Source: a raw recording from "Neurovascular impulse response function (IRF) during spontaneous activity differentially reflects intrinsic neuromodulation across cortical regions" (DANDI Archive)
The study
The authors use widefield imaging of the dorsal cortex in awake, head-fixed mice to compare spontaneous neuronal calcium, neuromodulator release and haemoglobin, while pupil, whisking and body movement track arousal.

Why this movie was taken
It is one of many resting-state recordings, with no stimulus; nobody chose it for what it shows. Female Thy1-jRGECO1a mouse with EEG electrodes and windows over both hemispheres, anterior up (the picture may be rotated or mirrored). Three panels show the same field: left, neuronal calcium (jRGECO1a); middle, norepinephrine (GRAB-NE); right, total haemoglobin from reflectance (dilating vessels brighten). Each pixel is shown as change from its clip median; brighter is more. Contrast is fixed per panel. Black is outside the exposed cortex. The 54 s excerpt has 181 frames, 0.3 s apart; in the middle and right panels every second frame is interpolated. Single cells are not resolved. Fluorescence was corrected for haemoglobin absorption, but vessel artefacts can remain; motion and bleaching were not corrected by the movie's makers. No spatial scale. Recorded separately: pupil 22-28% of eye diameter until about 32 s, then rising to 48% by 46-48 s; whisking highest at 32-34 s; body movement nearly flat, slightly raised at 30-32 s.

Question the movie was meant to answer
How do spontaneous calcium, norepinephrine and blood volume vary together across the cortex, and does their relation depend on arousal?

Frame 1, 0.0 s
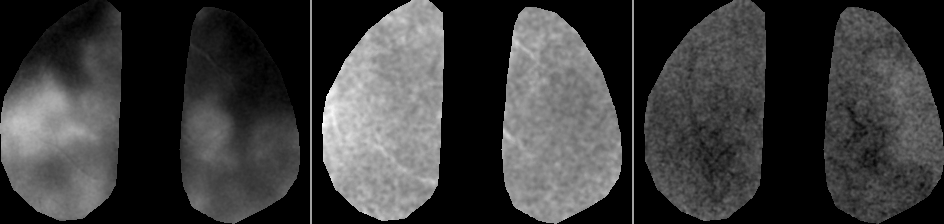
The dorsal cortex of an awake mouse is idling at low arousal, with a small pupil and strongly regional activity. Pyramidal neurons carry jRGECO1a, whose signal here sums calcium from many cell bodies and neuropil. Locus coeruleus axons branch across the whole cortex and release norepinephrine, which GRAB-NE reports outside cells. Pial and penetrating vessels set total haemoglobin. In other work, active neurons and their neighbours dilate arterioles, raising blood volume about a second later, while norepinephrine desynchronises the cortex (PMC10089924) and often constricts vessels, although locus coeruleus stimulation has raised flow in some studies (PMC12516802). With no stimulus, the recording asks how the three covary and whether arousal changes that.

Now, neuronal calcium is high across mid-lateral cortex of one hemisphere, probably somatosensory, low in the matching region of the other, and low in anterior cortex on both sides. This looks like a spontaneous regional event that is only partly bilateral. Norepinephrine signal is raised most along the lateral cortex of the hemisphere with the calcium patch (about 1.4% above its median there, against none in the other hemisphere), so it is not uniform; uneven release, sensor expression or a local artefact could each do this. The thin lines follow vessels and are probably residual haemoglobin or motion artefact. Blood volume is low, especially in posterior-medial cortex, where branching vessels stand out as holding less blood than their median. Blood volume does not mirror the calcium patch, but one frame cannot separate a delayed response from weak coupling.

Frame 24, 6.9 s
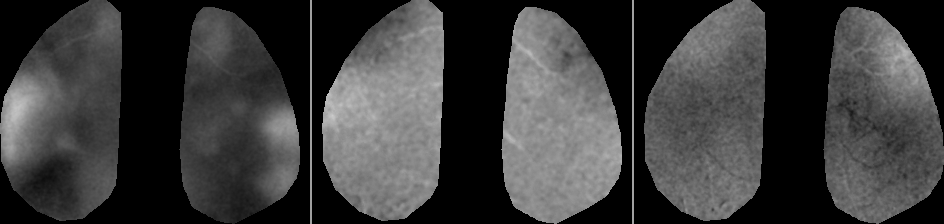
The cortex is generating large, slow, mostly bilateral calcium events, and blood volume follows them. The patch at 0.0 s did not grow into one: it had gone by 0.3 s, and both hemispheres were nearly silent at 0.9 s. Then, within 0.3 s, neurons across posterior and medial cortex of both hemispheres became active together, sparing the anterolateral edge. Activity broke up, shifting to lateral cortex, to paired anterolateral foci at 3.0 s, strongly to lateral cortex on both sides at 4.2 s and to anterolateral cortex at 5.4-5.7 s, before returning to lateral patches now. Paired sites suggest callosal or shared thalamic drive, as expected with a small pupil.

Blood volume tracks this about a second later. Anterolateral cortex, quiet at 1.2 s, held little blood at 2.4 s; active at 5.4-5.7 s, it has filled by now, most clearly in one hemisphere, where branching vessels stand out. Delay therefore explains much of the earlier mismatch.

Norepinephrine shows no clear surge. Its modest regional changes oppose blood volume while its vessel lines flip sign. The lines are probably artefact. The broad opposition is harder to dismiss: in a control clip from another mouse, with a sensor designed not to respond to norepinephrine, corrected fluorescence also shows vessel lines but follows blood weakly in the same direction (correlation about 0.25).

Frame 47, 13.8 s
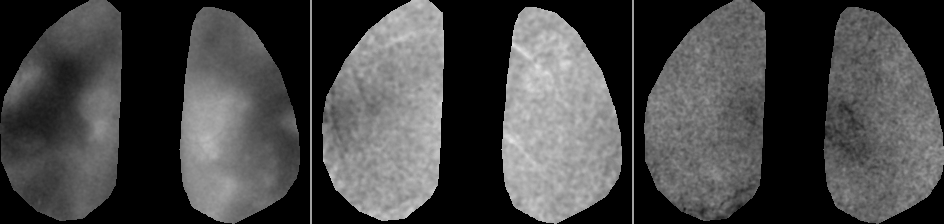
The cortex is still in its low-arousal rhythm, with calcium events alternating between lateral and medial networks and interrupted by a bilateral silence at 9.0 s, probably a down state. Lateral neurons, strongest in one hemisphere, fired near 9.3 s. They were quiet by 9.6 s, when paired medial areas became active, and a ring of activity around a quiet core was left by 10.2 s. Separate successive inputs explain this better than one wave spreading outward. Lateral cortex then fired strongly on both sides at 10.8 s and again at 12.6-12.9 s. Now it is quieter and posterior-medial neurons are active on both sides, unequally.

Blood volume rose in mid-lateral and posterior cortex from 10.2 to 11.4 s, as expected from the delay, but first and most clearly in the hemisphere with weaker calcium. Coupling is therefore not simply proportional. Medial vessels are low now, perhaps not yet having responded to the medial activity.

GRAB-NE stays about 1% above its median from 7.8 to 10.2 s while blood is low, then falls as blood rises. A small rise in norepinephrine is possible; simple absorption is an unlikely cause, because the mutant-sensor control shows no such broad opposition. Ring-shaped spots that come and go in one anterior region have no calcium counterpart; their cause is unclear.

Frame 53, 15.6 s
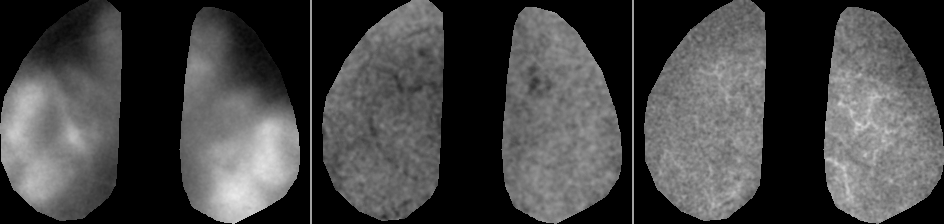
The medial vessels low at 13.8 s have now filled, supporting the earlier suggestion that they had not yet responded to medial neuronal activity. Their branches began to stand out by 14.4 s and kept filling, most strongly in the hemisphere whose medial neurons had been more active. Dilating pial arteries probably lead this rise, with fainter filling of the tissue between them.

Neurons change faster than vessels. One hemisphere's mid-lateral cortex, probably somatosensory, fired strongly at 14.7 s with little response in its partner, and had gone quiet by 15.0 s, leaving paired medial foci. Posterior cortex, probably visual, then lit up on both sides within 0.3 s. Activity now extends laterally while anterolateral cortex is silent. This could be spread or successive inputs; sampling is too slow to tell. The newest events are too recent to explain much of the present filling.

GRAB-NE signal fell broadly, by about 1.5% since 13.8 s, as blood rose, and its vessel lines are now dark. The lines are probably residual artefact. The broad fall may begin a real decline in norepinephrine, since a sensor that cannot respond to it does not fall as blood rises, but single samples of that control flicker by a similar amount.

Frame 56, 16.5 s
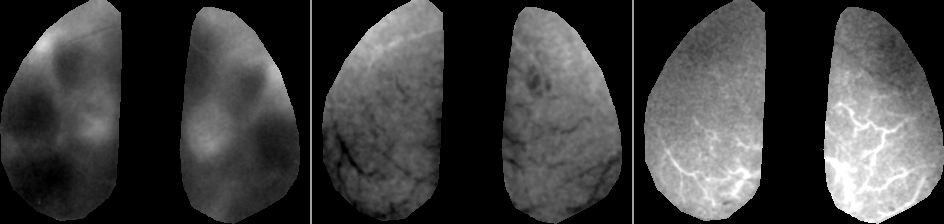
A wave of posterior activity peaks and then shuts off, while vessels continue to fill in response to what came before. Posterior-medial neurons became active on both sides at 15.9 s, and by 16.2 s posterior cortex, probably visual, fired strongly in both hemispheres, somewhat harder in one, while the other was more active laterally. Within 0.3 s, posterior and lateral cortex fell quiet on both sides, leaving weak paired medial patches and newly active anterolateral edges. So rapid and bilateral a drop suggests shared withdrawal of excitation, perhaps a cortical down state, rather than gradual fatigue.

Pial branches and intervening tissue filled steadily across posterior cortex, most in the hemisphere with the slightly weaker posterior burst, whereas recently silent anterolateral cortex lost blood. This fits the delay; the strongest burst is too recent to have driven it.

GRAB-NE dims posteriorly and brightens anteriorly, opposing blood volume region by region. Residual absorption could do this, but the mutant-sensor control shows the reverse relation between regions, and the dimming is not greatest in the fuller hemisphere. Regional norepinephrine levels opposing blood are therefore possible, though the vessel lines remain artefact.

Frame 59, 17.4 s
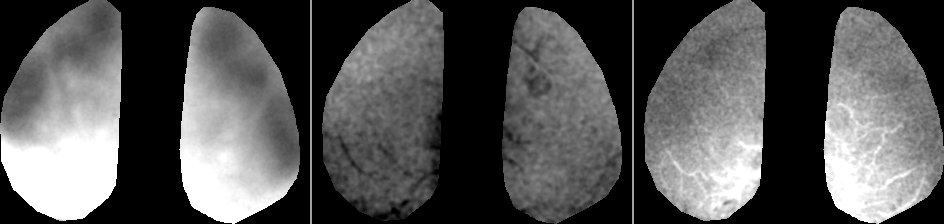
Posterior cortex, probably visual and neighbouring areas, has fired its largest burst of this stretch on both sides. Its medial part is at the display ceiling in both hemispheres; laterally it is stronger in the hemisphere that also led slightly at 16.2 s. The burst ends a rapid alternation: posterior neurons rose moderately at 16.8 s as the anterolateral edges fell silent, the edges reactivated at 17.1 s while posterior cortex quietened, then posterior calcium surged within 0.3 s. The quiet at 16.5 s therefore looks more like one trough of a bilateral oscillation than a sustained down state. Its true frequency is uncertain because it flips at the sampling rate. Thalamocortical rhythm is a plausible source.

Posterior-medial blood volume reaches its highest level so far on both sides, about 1.2 s after the 16.2 s burst, as delayed dilation predicts. It is too early for the newest burst to contribute. Posterolateral filling in the fuller hemisphere is already easing, while anterior blood volume partly recovers.

GRAB-NE dipped posteriorly at 16.8 s, partly recovered now, and shows no surge matching the neuronal burst. Posterior blood changed too little for absorption to explain that flicker, and a norepinephrine-insensitive sensor flickers nearly as much between samples. The lower level across the last two seconds is more informative than either step.

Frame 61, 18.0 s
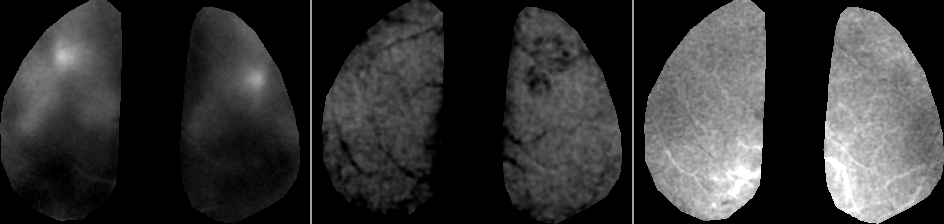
The large posterior burst has ended in near-silence on both sides, and activity has moved forward. By 17.7 s most posterior neurons had fallen to moderate calcium, with a remnant at the posterolateral edge of the more active hemisphere. By 18.0 s posterior cortex was quiet, while small paired foci in anterolateral cortex, dark just before, became active together. They are probably sensorimotor areas; a band also runs along lateral cortex in the burst hemisphere. Callosal or shared thalamic input could pair them. The posterior silence is deeper than at 16.5 s, so a post-burst down state, from synchronous inhibition or hyperpolarisation, is plausible.

Blood volume stays high posteriorly, although it has begun to fall there, and rises diffusely in anterior tissue, too early to be a response to the new foci. The burst hemisphere shows no clear extra filling 0.6 s later.

GRAB-NE has dimmed broadly to its lowest level so far, about 2% below its median. Anterior cortex loses about 2% for only about 0.5 micromolar more haemoglobin, more than absorption would readily produce, and the mutant-sensor control shows no such opposition. With the pupil small and shrinking, a real decline in norepinephrine is plausible, although its vessel lines remain artefact.

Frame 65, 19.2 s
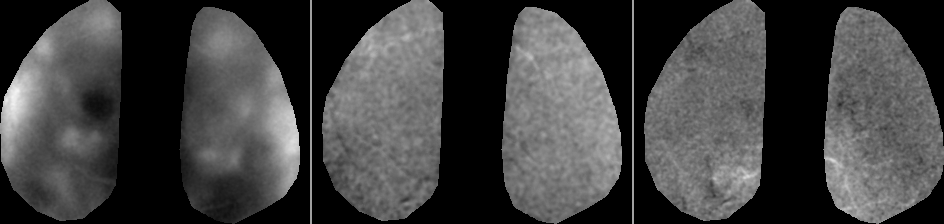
Neurons escape the posterior silence within 0.3 s, and activity shifts to lateral cortex while blood volume falls. Any post-burst down state was therefore brief. Lateral cortex, probably somatosensory or auditory, was active on both sides by 18.3 s, first more strongly in one hemisphere. Calcium was then broadly moderate, before medial neurons fell quiet on both sides at 18.9 s and paired anterolateral foci returned. Now both lateral edges are strongly active, with matching foci in posterior-medial cortex, consistent with callosal or shared thalamic drive.

Vessels empty across the whole cortex, leaving only the posterior-medial branches relatively full. Posterior blood fell steadily after 17.4 s, so that burst produced no visible extra filling at the expected delay, another sign that coupling is not proportional. So general a fall suggests a shared vascular component, such as vasomotion, on top of local coupling.

GRAB-NE brightens by nearly 2% as blood falls, last in posterior cortex where blood lingers, and its dark vessel lines and rings fade. The lines and rings are probably vascular artefact. The broad rise opposes blood in a way the mutant-sensor control does not, so some norepinephrine recovery is possible, but the stable small pupil gives no support for an arousal-driven surge.

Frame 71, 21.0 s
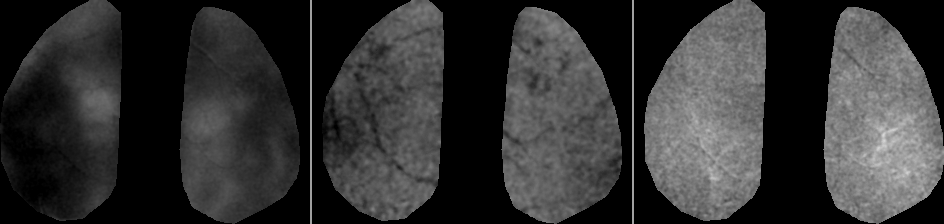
The cortex swings between posterior-lateral bursts and quiet, ending in its deepest silence of this stretch while vessels refill. Paired anterolateral foci, probably sensorimotor, stayed active at 19.5-19.8 s, then fell silent as posterior and lateral neurons fired on both sides at 20.1 s. These quietened at 20.4 s and burst again at 20.7 s, with true frequency again uncertain at this sampling. By 21.0 s nearly all cortex is silent, except for paired medial foci that had been suppressed at 19.8 s. A down state with shared inhibition is plausible, sparing a medial network.

Medial vessels were emptiest at 19.8-20.1 s, where neurons had been silent about a second earlier, supporting delayed local coupling. Blood then rises everywhere, most in one hemisphere's posterolateral branches. The 20.1 s burst may contribute, but the breadth again suggests shared vasomotion.

GRAB-NE had not returned to its early level even when blood had: at 19.8 s it lay about 0.7% below its median, whereas around 7.8-10.2 s, with blood equally low, it lay about 1% above. This points to a real fall in norepinephrine beneath the blood-related swings. It now dims again as blood rises, with dark vessel lines that are probably artefact; its darkest lateral patch is in the less-filled hemisphere, which absorption would not predict.

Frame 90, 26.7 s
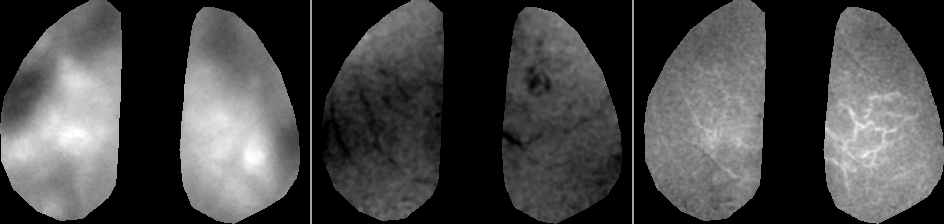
The cortex sinks into two still deeper silences, each broken by strong bursts, and ends broadly active, with pial vessels responding unequally. After brief activity at 21.3 s both hemispheres fell almost wholly silent at 21.6 s. By 21.9 s mid-lateral neurons of one hemisphere, probably somatosensory, were firing intensely, with weaker posterolateral activity opposite. By 22.8 s this had subsided, leaving small paired anterior foci. Mid-lateral neurons burst again at 23.7 s, joined by broad bilateral activity at 24.0 s, before a second near-total silence at 24.6 s. Activity then became central and bilateral, while one posterior area stayed suppressed at 24.9 and 25.8 s without a matching contralateral dip. By 26.7 s it had rejoined, leaving anterolateral cortex least active, so local as well as shared input probably shapes these states.

Posterior vessels filled on both sides at 22.8 s, then subsided; anterior and medial blood was lowest at 23.4 s, although small anterior foci had been firing. Central branches now fill sharply in one hemisphere, though recent calcium was comparable in both, so vascular responsiveness or vasomotion probably adds to neuronal drive.

GRAB-NE stays 1-2% below its median throughout, even when blood briefly returns to its median near 23.4-24.0 s. A sustained low norepinephrine level, fitting the small pupil, is more plausible than absorption alone; nothing indicates a surge.

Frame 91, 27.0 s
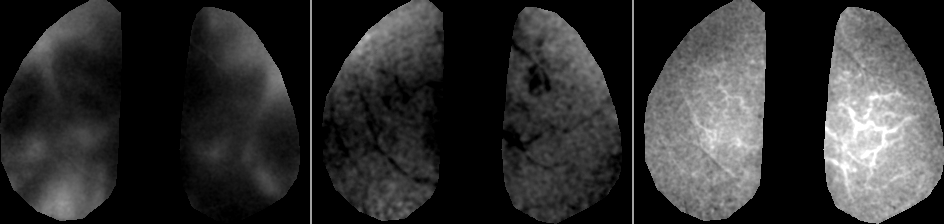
Cortical neurons drop from broad activity into near-silence within 0.3 s, while vessels keep filling in response to earlier drive. Central and medial calcium collapses on both sides, including the strong posterolateral focus in one hemisphere. So synchronous a fall favours a shared withdrawal of excitation, probably a brief down state, over independent local recovery. It is incomplete: the anterolateral edges retain weak paired activity, and the posterior pole stays active in only one hemisphere, so local input or timing still matters.

Pial branches brighten further in the hemisphere where they were already fuller, and more modestly in the other, along with the tissue between them. Vessels filling over silent neurons fits the delayed response to the preceding active state, though the asymmetry still needs a vascular explanation.

GRAB-NE reaches its lowest level so far, about 2.3% below its median, with the pupil also at its smallest. Its vessel lines darken as blood rises and are probably artefact, but medial cortex dims broadly too, which the mutant-sensor control gives no reason to expect from absorption. Low norepinephrine accompanying dilated vessels is therefore plausible. The slight anterior brightening is too small to be convincing release.

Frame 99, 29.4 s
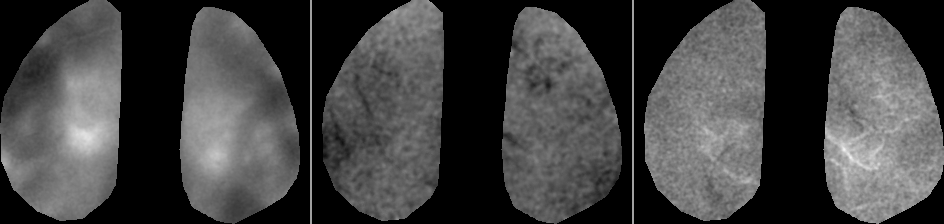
The cortex escapes its near-silence within 0.3 s, then cycles through another bilateral quiet period while blood volume peaks and drains. At 27.3 s mid-lateral neurons fire on both sides as the posterior poles fall silent, so the 27.0 s down state was very brief. Paired medial areas are suppressed by 27.6 s and stay so through a wider silence at 28.5 s, which spares a mid-lateral focus in one hemisphere. By 29.4 s medial neurons are strongly active on both sides and lateral cortex is quieter. Such mirrored suppression and recovery suggests callosal or shared thalamic control; rebound excitability is possible.

Blood volume peaks at 27.6 s, about 0.9 s after the broad 26.7 s activity, as delayed dilation predicts. Pial branches and tissue then lose blood from about 27.9 s, despite the 27.3 s activity; only medial branches in the fuller hemisphere stay prominent. Recovery from earlier dilation or vasomotion probably outweighs the newer drive, with the 28.5 s silence perhaps adding to the late fall.

GRAB-NE stays near its floor until 28.2 s, then rises about 1% as blood falls and its vessel lines fade, although one lateral patch stays dark. The lines are probably artefact; the rise may be a slight norepinephrine recovery, too small and slow to call an arousal-related surge.

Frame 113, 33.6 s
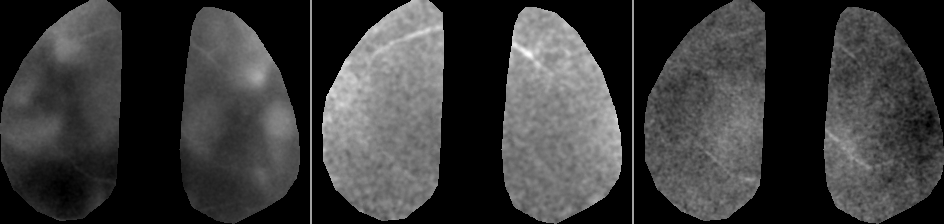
The cortex appears to be leaving its low-arousal rhythm, with the first convincing hint of norepinephrine release. Activity first travels in regional, bilateral steps: posterior-medial neurons fire at 30.0 s, anterior neurons at 30.9 s over silent posterior cortex, and medial and posterior neurons strongly again at 31.8 s. Calcium evens out at a moderate level from 32.4 to 33.0 s. Anterolateral neurons then fire as sharp, mirrored foci at 33.3 s, possibly whisking-related sensorimotor activity, and persist weakly by 33.6 s beside small lateral foci and a silent posterior cortex.

Vessels follow the earlier steps about a second later: posterior-medial branches fill by 30.9 s, anterior ones at 31.5-32.1 s. GRAB-NE darkens exactly there, including the rings, so these sharp features are probably vascular.

Between 33.0 and 33.6 s GRAB-NE brightens across both hemispheres while blood falls, most laterally. Peak whisking and the start of pupil dilation favour real release, perhaps with vasoconstriction. Reduced absorption may contribute, but medial cortex also brightens while keeping more blood, and the mutant-sensor control gives no broad inverse relation. Anterior vessel lines turn bright without emptying, suggesting motion or imperfect correction.

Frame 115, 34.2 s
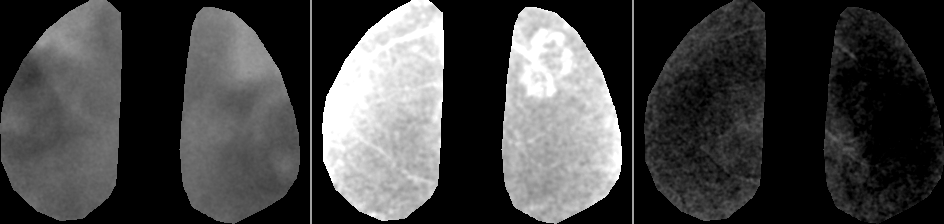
The cortex crosses into a more aroused state: norepinephrine probably surges across it while blood volume plunges and regional neuronal bursting gives way to even activity. Paired mid-lateral areas, probably somatosensory, and anterolateral foci fire strongly at 33.9 s, perhaps driven by whisking. Within 0.3 s these bursts vanish, leaving moderate, nearly uniform calcium, slightly higher anteriorly. This is not another silent down state; it fits desynchronisation, though it must persist to be convincing.

GRAB-NE has risen about 3.2% in 1.2 s, everywhere, more than the whole range of the mutant-sensor control clip, strengthening the case for locus coeruleus release as the pupil starts to dilate. It rises most laterally in one hemisphere, whereas lateral cortex of the other loses most blood, so unmasking of fluorescence by falling absorption cannot explain it all. Bright rings and vessel lines remain probable artefacts.

Vessels empty despite the fresh neuronal burst, which is too recent to refill them. Noradrenergic constriction is plausible, but blood was already falling and the two signals move together within the 0.6 s sampling, whereas constriction should lag release. Medial branches retain some blood.

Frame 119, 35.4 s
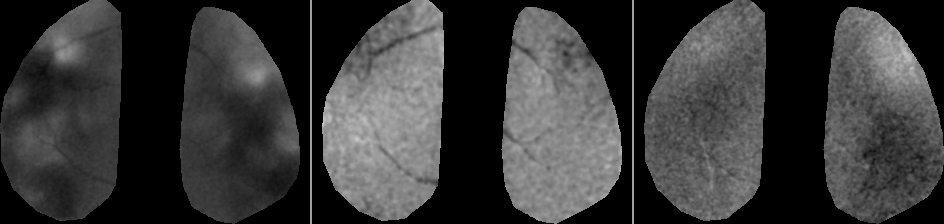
The cortex slips back from even activity into regional bursting while its vessels refill, so the spatial evenness suggested at 34.2 s did not last. Anterior neurons strengthen on both sides at 34.5 s and burst along both anterolateral edges at 34.8 s over quiet posterior cortex. The burst then fades, leaving sharp paired foci, probably sensorimotor and perhaps driven by recent whisking; callosal or shared thalamic input could pair them.

Blood volume rises broadly, first and most in one hemisphere's anterolateral cortex, where filling is visible by 34.8 s. The 33.3-33.9 s activity there fits the delay better than the newest burst, whose contribution could come later. Similar calcium opposite produces weaker filling, so vascular responsiveness also matters.

GRAB-NE falls about 2% within 1.2 s as blood returns, although the pupil is still dilating. Yet it settles near its median, clearly above the 1-2% deficit held from about 21 to 33 s, so the peak looks like a brief pulse on a raised baseline rather than a complete return. It also dims over lateral cortex that remains blood-poor, which fits clearance. Its vessel lines and rings flip from bright to dark, supporting artefact there.

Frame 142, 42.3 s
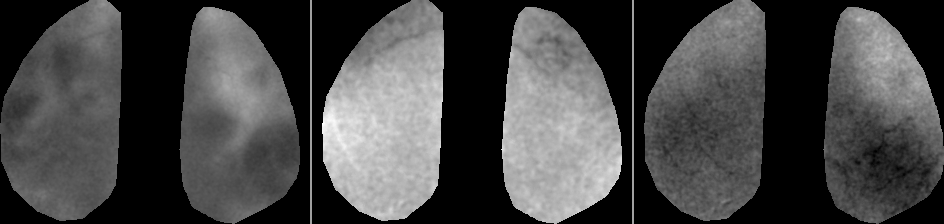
Pupil dilation has not yet abolished regional bursting, while norepinephrine signal holds above its low-arousal level. Anterolateral neurons of both hemispheres fire very strongly at 35.7 s, then sharpen into paired anterolateral and mid-lateral foci by 37.8 s. Lateral cortex of both hemispheres fires very strongly at 39.0 s as those anterior sites quieten. By 41.1 s anterior cortex is active over silent posterolateral cortex, and now calcium is more even, though still patterned in one hemisphere. These events are regional: the whole-cortex swings and silences seen before 33 s have not returned.

Vessels fill in anterolateral cortex at 36.0-37.2 s, after the 35.7 s burst, and beside the lateral burst by 39.9 s, but clearly in only one hemisphere each time, so coupling remains unequal. Blood is now high anteriorly there and low posteriorly on both sides, matching the 41.1 s activity after the usual delay; constriction may deepen the posterior loss.

GRAB-NE flickers between about -0.6 and +1.2%, no more than a norepinephrine-insensitive sensor does from sample to sample, so separate release events cannot be read from it. Its average, though, is well above the 16-33 s level, and is so even at matched blood volume. Sustained norepinephrine with arousal is therefore plausible. It is brightest laterally in the hemisphere opposite the deepest blood loss.

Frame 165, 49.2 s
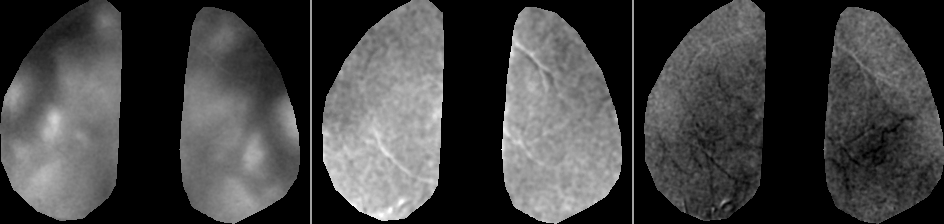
Norepinephrine probably stays elevated through peak pupil dilation, and arousal has changed the neurons in one respect: regional bursts persist, but the whole-cortex swings have shrunk. Since 34 s the mean calcium of the dorsal cortex has varied about half as much as before 33 s, with no near-total silence, which fits a partial desynchronisation. Paired anterolateral neurons fire at 43.5 s, lateral cortex of both hemispheres at 45.0 s, and one side alone at 45.6 s before falling suppressed by 46.8 s. Paired anterior activity at 47.1-48.0 s gives way to anterior silence and mirrored mid-lateral foci, probably somatosensory.

Anterior vessels fill in one hemisphere at 43.2-43.5 s, and GRAB-NE rings darken exactly there, supporting a vascular origin. The 45.6 s burst leaves no clear local filling at 46.8 s. Blood is now low through posterior and medial cortex, with emptied branches, so noradrenergic constriction may be overriding local drive, though vasomotion could do this too.

GRAB-NE averages about 0.7% above its median, with short dips at 43.2 and 45.0 s that are within the flicker of a norepinephrine-insensitive sensor. The latest small fall, as blood falls, is equally hard to interpret. One anterior vessel is bright in both signals, probably from motion.

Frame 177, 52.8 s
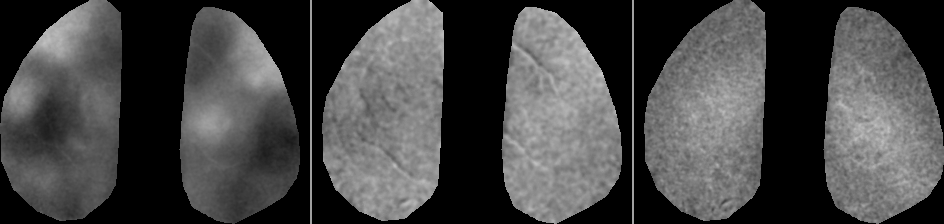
Blood vessels refill while the norepinephrine signal eases back toward its median, and neurons keep bursting regionally. Paired anterolateral foci fire at 49.8 s, then fall silent at 50.4 s over active central cortex on both sides. A lateral-posterior burst follows at 51.0 s, stronger in one hemisphere, and the mid-lateral cortex of the other fires intensely at 51.3 s. Now anterolateral neurons are active again over mirrored mid-lateral suppression, with a central focus mainly in one hemisphere.

Pial branches in the hemisphere with the stronger 51.0 s burst fill from then and peak at 51.6 s, about a second after the central activity. By 52.2 s they fade into diffuse tissue filling, as expected if arteriolar dilation feeds the microvessels beneath. The lateral burst may add to this. The other hemisphere's mid-lateral cortex fills later and more weakly, about a second after its own burst.

GRAB-NE averages lower from 52.2 s than over the preceding seconds, with no clear dark imprint of the brightest branches, so absorption alone is unlikely. Some clearance is possible, but a change below 1% lasting two samples is within the flicker of a norepinephrine-insensitive sensor. Blood recovered at 49.8 s with no fall in GRAB-NE, so constriction does not simply track norepinephrine from moment to moment.

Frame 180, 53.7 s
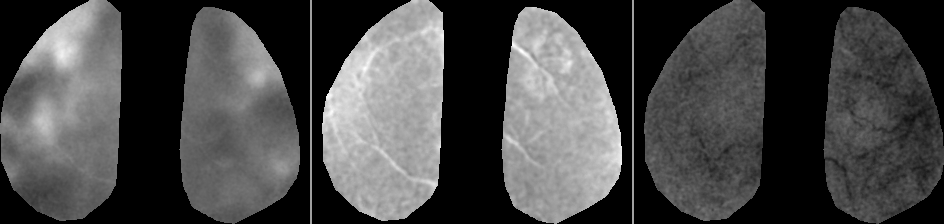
The cortex empties of blood within a second while the norepinephrine signal begins to climb. Blood falls everywhere from 53.1 s, and pial branches now stand out as emptied, most in lateral cortex of the hemisphere whose mid-lateral neurons were deeply suppressed at 52.8-53.1 s. Loss of neuronal drive probably deepens the fall there, but its breadth needs a shared cause.

GRAB-NE brightens on both sides, most laterally in the hemisphere opposite the deepest blood loss, as at 34.2 s. Absorption alone does not predict that, so a new pulse of release is possible, though so brief a rise cannot yet be told from sensor flicker and its bright rings and vessel lines remain probable artefact. Blood is already falling by 53.4 s, before GRAB-NE has clearly risen, so constriction by this rise is not an obvious cause.

Calcium evens out partly at 53.4 s, then sharp anterolateral foci return on both sides, with a strong mid-lateral focus in one hemisphere. Regional bursting thus continues at a large pupil.

